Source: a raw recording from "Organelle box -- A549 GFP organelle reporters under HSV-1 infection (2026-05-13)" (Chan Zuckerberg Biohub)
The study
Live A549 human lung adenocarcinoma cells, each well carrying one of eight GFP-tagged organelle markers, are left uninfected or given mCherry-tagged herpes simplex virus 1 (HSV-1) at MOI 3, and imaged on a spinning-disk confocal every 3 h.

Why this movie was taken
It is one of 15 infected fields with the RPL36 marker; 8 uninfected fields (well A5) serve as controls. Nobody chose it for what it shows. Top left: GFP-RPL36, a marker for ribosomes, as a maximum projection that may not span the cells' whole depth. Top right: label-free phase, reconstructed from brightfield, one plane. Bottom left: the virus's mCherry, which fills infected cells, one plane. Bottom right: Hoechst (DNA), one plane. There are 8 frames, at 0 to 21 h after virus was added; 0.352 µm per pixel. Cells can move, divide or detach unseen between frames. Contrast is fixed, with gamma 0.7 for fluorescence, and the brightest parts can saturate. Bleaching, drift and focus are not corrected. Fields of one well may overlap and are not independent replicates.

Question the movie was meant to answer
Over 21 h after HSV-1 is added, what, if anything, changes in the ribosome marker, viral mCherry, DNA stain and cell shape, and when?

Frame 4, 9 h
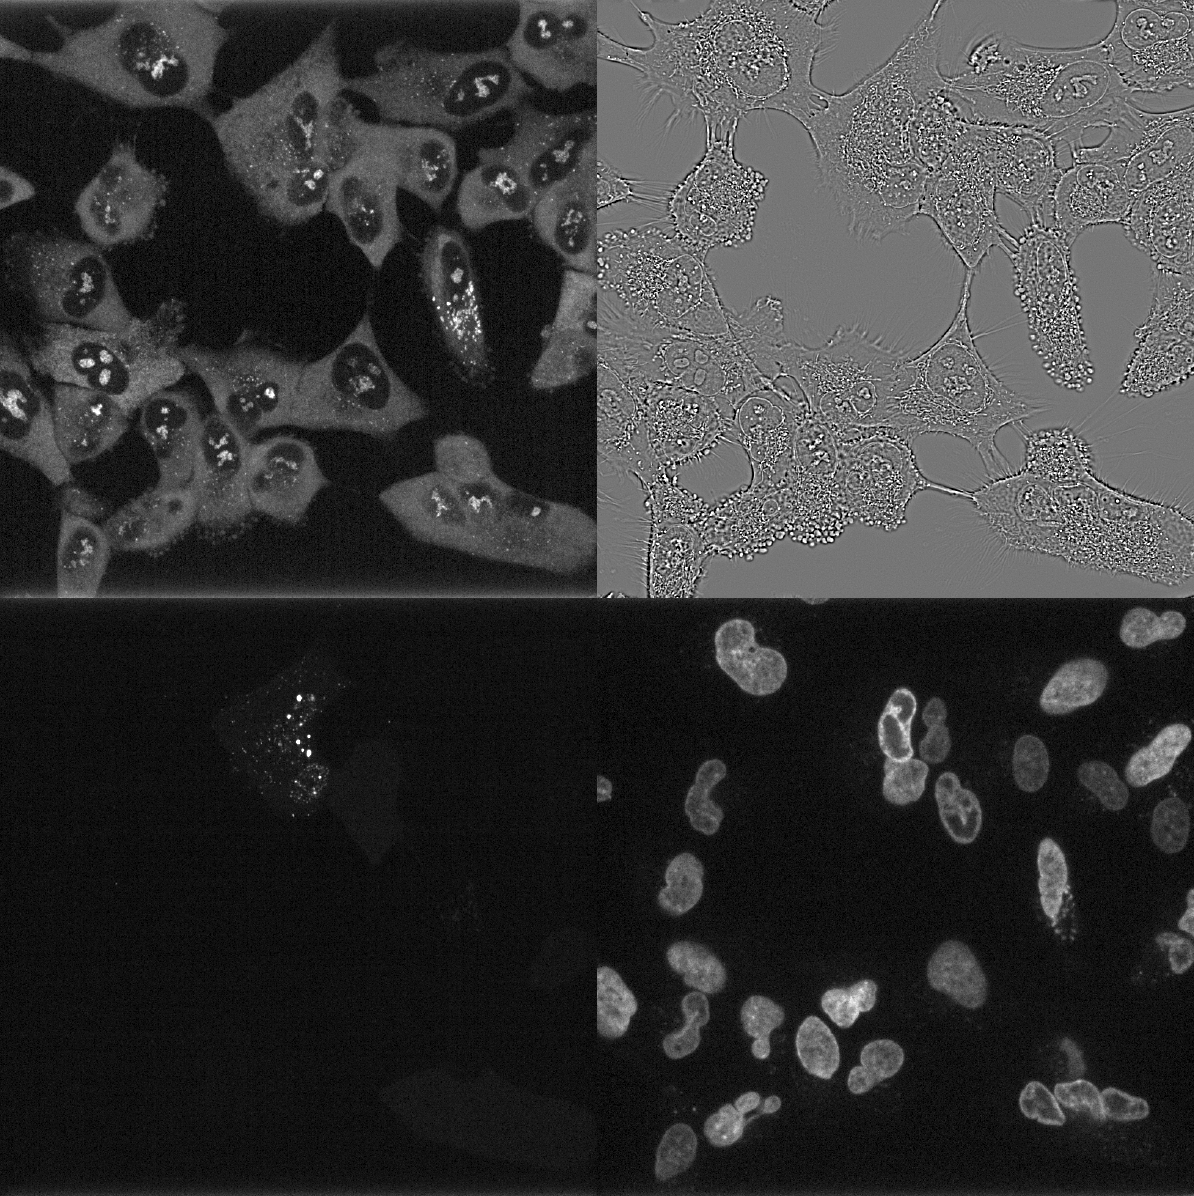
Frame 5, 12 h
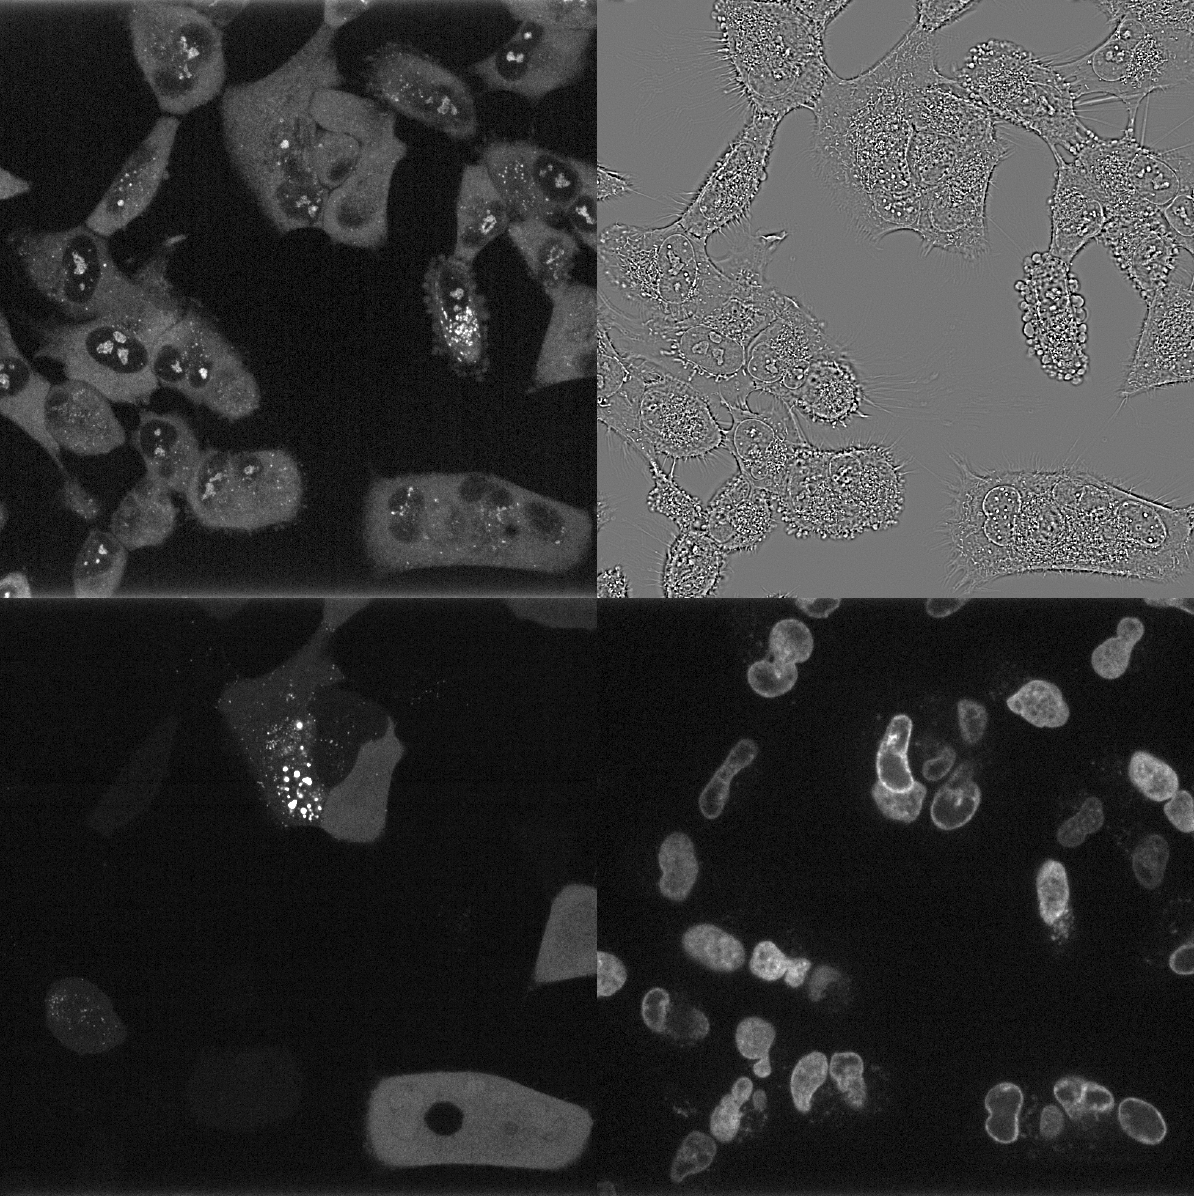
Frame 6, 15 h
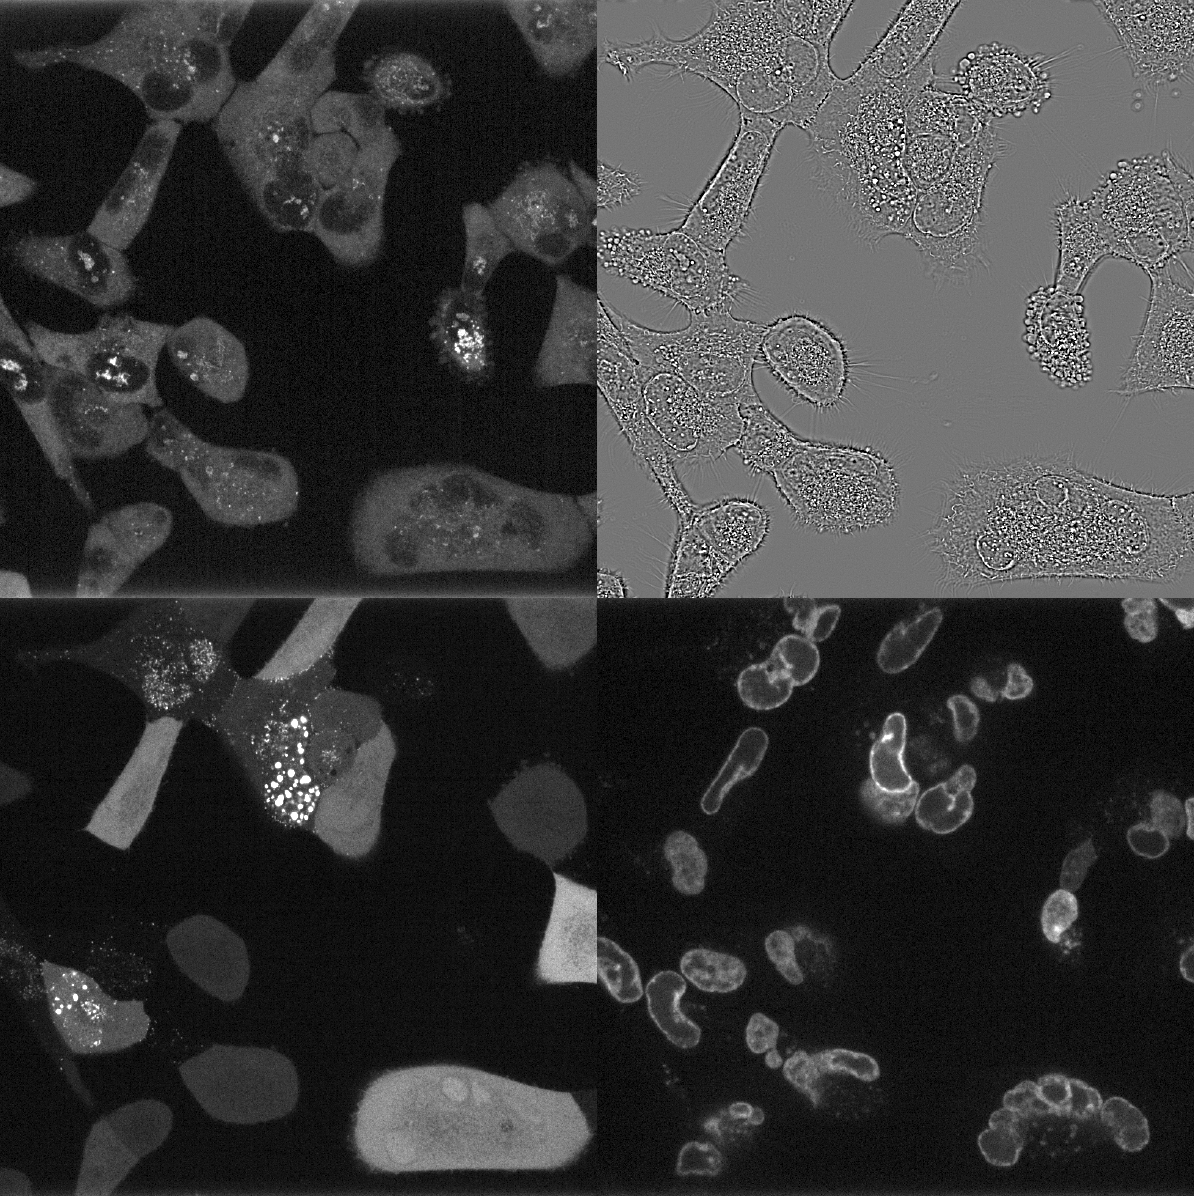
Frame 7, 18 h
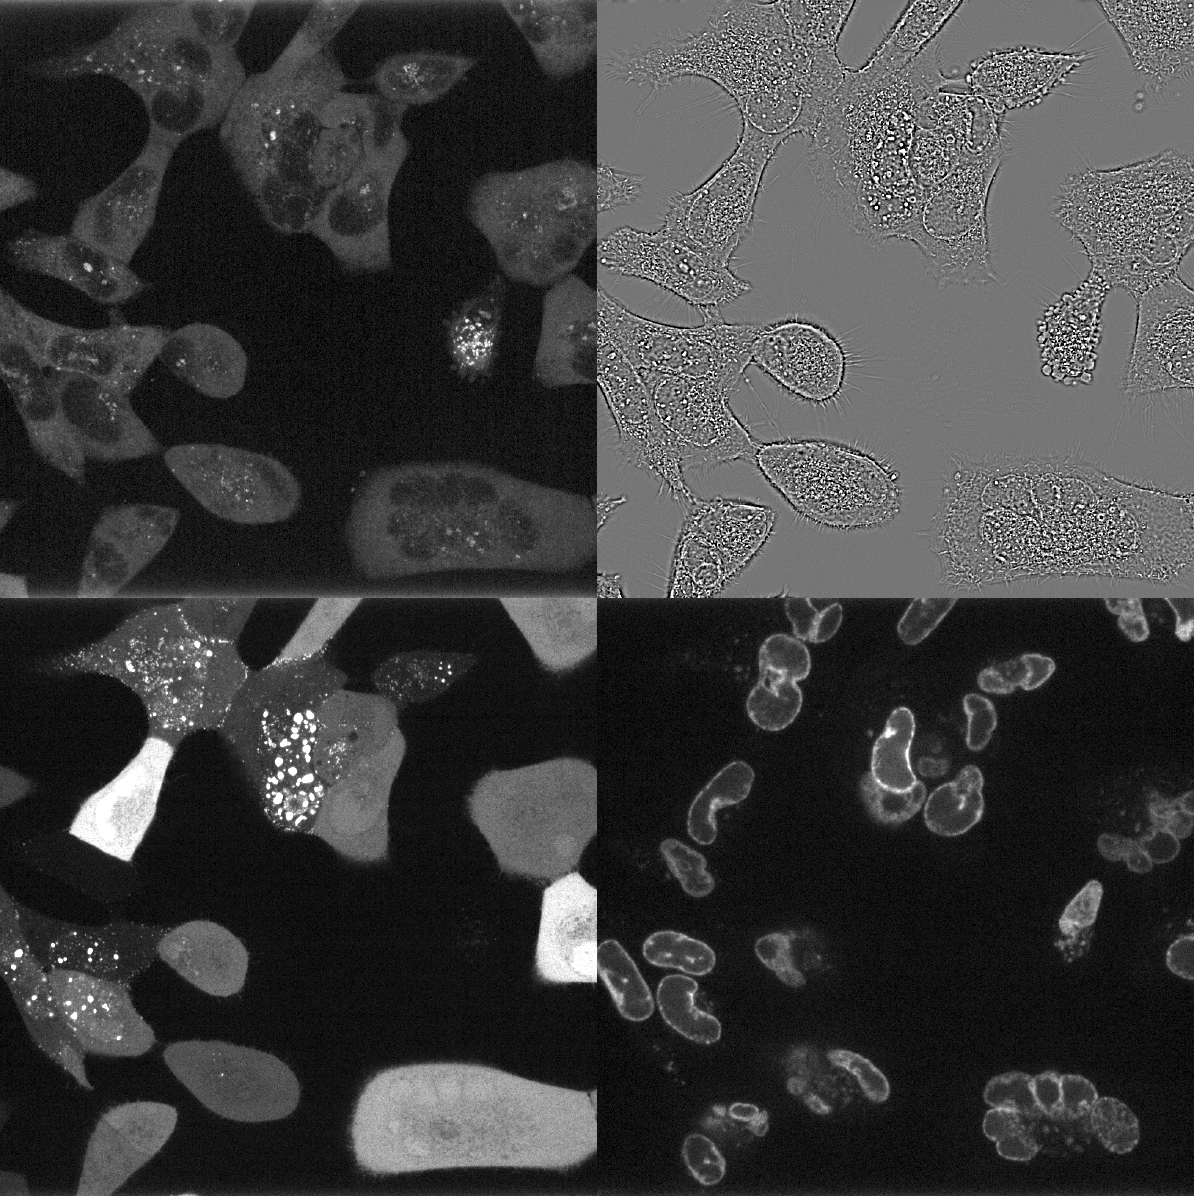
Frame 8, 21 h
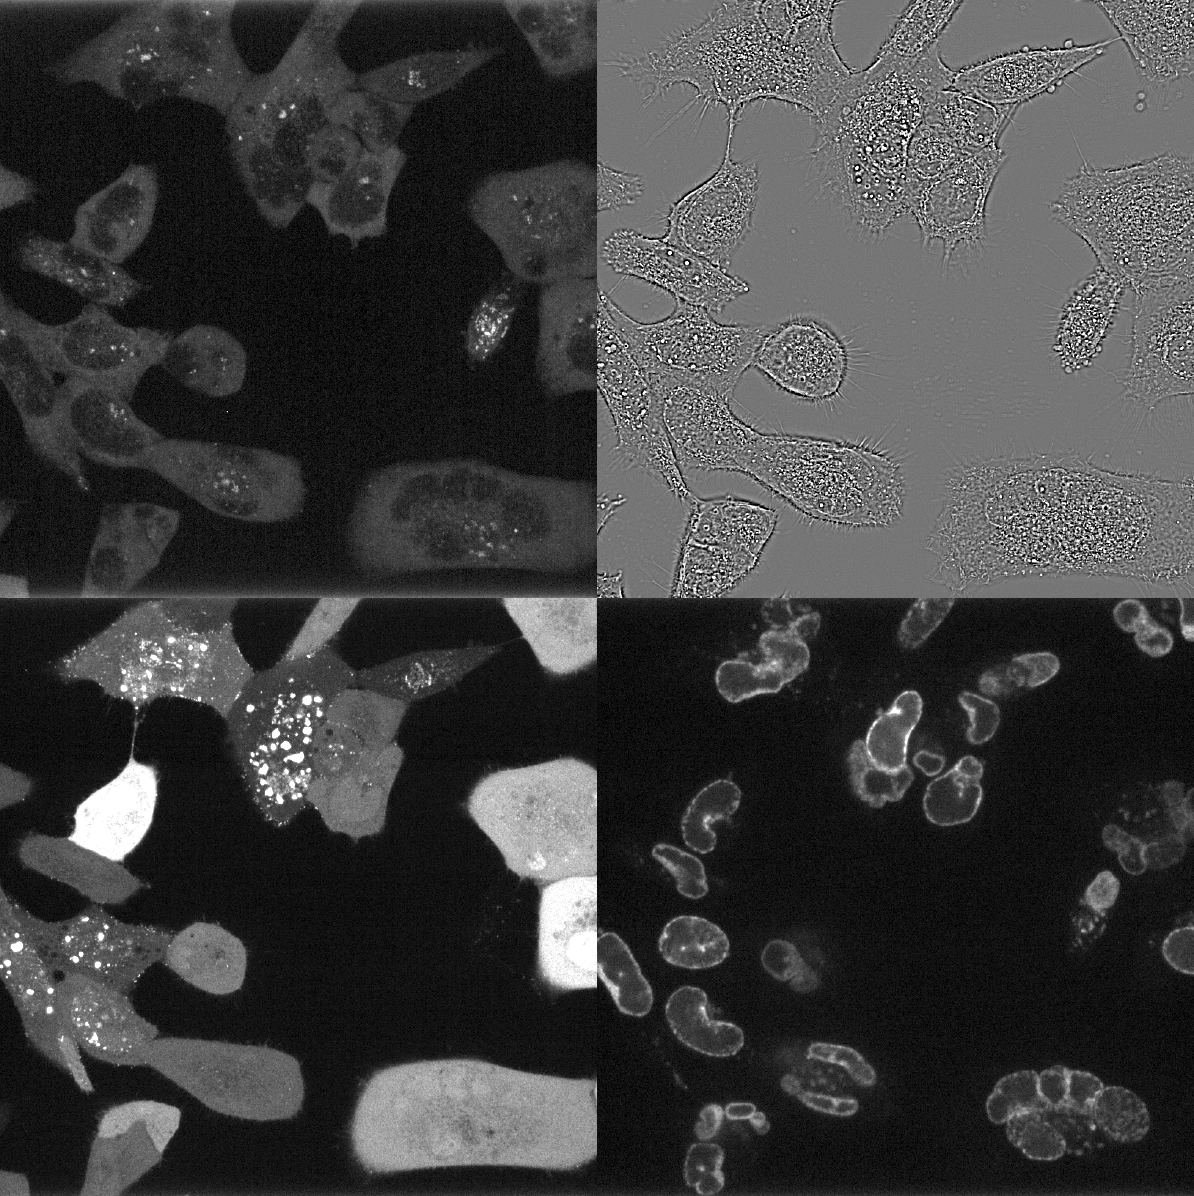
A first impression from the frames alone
Viral mCherry takes two lasting forms, nuclear-centred droplets over a dim fill or a bright even fill, even in touching cells. Seen: from 9 h the upper-central cell makes mCherry puncta that grow into large droplets over a weak fill. The cell pressed against it fills evenly, and the border between them stays sharp to 21 h. Upper-left, lower-left and upper-right cells join the droplet class; the bridging cell, right-hand cells and lower-right mass join the even class. The background describes a reporter that fills infected cells, so droplets are not explained by it. Known: tagged HSV-1 capsid protein can aggregate in nuclei. Inference: the forms could reflect two viral genotypes in the stock (intact fusion versus cleaved or free mCherry), a different block in capsid assembly, or a host-cell state. The droplets are present at the first detectable reporter, so they are not simply a late stage of the even form.

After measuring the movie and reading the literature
Viral red protein clumps in some infected nuclei
In some herpes-infected cells the virus's red label gathers into bright clumps mainly in the nucleus while in touching neighbours it spreads evenly; most nuclei keep their pattern, but a few even ones later gain clumps and others are in between.

What cannot be tested comes first: the construct is not named, and no clone, capsid stain or z-stack exists, so the cause of the two patterns is open.

Herpes simplex virus builds its capsids in the nucleus, and a fluorescent tag on a capsid protein often makes that protein clump there. The first reader saw two lasting forms of viral mCherry, clumped and even, and suggested two viral genotypes.

The contrast is real. The upper-central cell has no foci until 6 h, 23 at 9 h and 69 at 18 h. At 9 h 95% of focus area lies inside nuclei, at 21 h 77%; by then 11 of 25 large foci fall outside the Hoechst outline. The touching cell stays even to 21 h at a comparable fill. Both patterns occur in three of three other infected fields; two of two uninfected fields show none beyond one faint spot.

In the main field the forms last: 12 of 12 scorable nuclei kept theirs, which supports the first reader. Across four fields, 27 of 48 nuclei followed over time stayed focal or stayed even. Of 27 that began even, four ended focal; one is doubtful, and the other three, in fields 11, 13 and 6, gained several, one and two foci. Seven of 55 nuclei were intermediate at the end and five too bright to judge. Foci and dim fill do not go together strictly, since fill overlaps between the forms. So there are two common patterns with exceptions, not two sealed classes.

Nuclei in one multinucleate cell usually agree: six of nine groups. Two groups hold both focal and even nuclei. In the clearest-looking case, in field 13, the beaded nucleus is simply further along, judged by its DNA.

My best guess, at about 55%, is a capsid-type mCherry fusion that clumps to a varying degree. Published HSV-1 VP26 fusions show single, grainy and aggregate nuclei in one culture, with aggregates increasing over time; these contain capsid proteins but mostly no capsids. A mixed stock, about 30%, fits the persistence and the agreement among nuclei, and fits the three switches less well. The record's wording, that mCherry fills cells, speaks against a pure fusion.

One mCherry plane, 3 h steps, clipped pixels, hand-placed circles, thresholds set after viewing and a single well limit this. Projection is not involved. No paper accompanies the record. The result is a likely new case of a known tagging effect, and a caution that mCherry here is not a plain cell-fill reporter.

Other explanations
Mixed viral genotypes (fusion versus free or cleaved mCherry): about 30%, raised after the recheck. For: 12 of 12 persistence in the main field, sharp contrast at equal fill, weak two-cluster preference, 6 of 9 scorable multinucleate groups with all nuclei in one class. Against: 3 late switches and 7 intermediates, which mixed infection or cell fusion could also produce. Needs clones; cannot be run.
Host-cell state or block in capsid assembly: about 10%. Needs capsid stain; cannot be run.
Lysosomal or autofluorescent material: under 5% for nuclear foci (inside Hoechst outlines, 0 at 0-6 h, lacking in controls, GFP r 0.06-0.12); undecided for the cytoplasmic puncta.
Imaging: mCherry is one plane, so foci can be missed and a nucleus may seem to switch when focus shifts, especially the cells with one or two foci; no projection or averaging is involved in mCherry. Downsizing and gamma cannot make foci beside an even neighbour. Clipping hides foci in bright cells (5 of 55 saturated). 3 h steps can hide brief states.

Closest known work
Nearest, opened: PMC3432071: FP-tagged HSV-1 VP26 forms nuclear aggregates, cells scored none / single / grainy / aggregate at 4-12 h; aggregates contain capsid proteins, mostly no capsids, and are neither PML bodies nor replication compartments. Same: nuclear foci and grains, mixed phenotypes in one culture, rising with time. Differs: known fusion, mostly Vero, fixed cells. Left as new: only the live follow-up of single nuclei in A549 (27 of 48 unchanged, 3 late switches) and the even-fill class with a mCherry virus of unknown construct.
Opened by keyword: PMC5138200: three-colour HSV-1 shows a limited number of genomes start expression per cell; relevant to the genotype rival; no foci in the passages read.
Abstracts only: PMC2913958 (VP26 mutation, nuclear capsid aggregation); PMC3116869 (PRV VP26-mRFP in nuclei, separate filling reporter); PMC7948757, PMC6570482, PMC10374626 (HSV-1 single-cell heterogeneity).

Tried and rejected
Watershed of cells on mCherry split cells and nuclei and was dropped. Fixed nuclear circles, frame 8, n=72 unsaturated: unimodal ratio (BIC 243.3 one, 255.8 two) and Spearman -0.73 with fill, but the circles crossed cell edges, bright cells clipped and fill is the denominator; not used. Redone with tighter circles and Hoechst tracking, then classed and counted with scores below 0.5 cut. My first version treated switching as a general refutation; the count (3 of 27 even starters, 0 of 12 in the main field) did not support that and it is withdrawn. GFP match for the foci and autofluorescence rejected. Searches for mixed stocks or reporter loss and for differing nuclei in one syncytium gave no match.

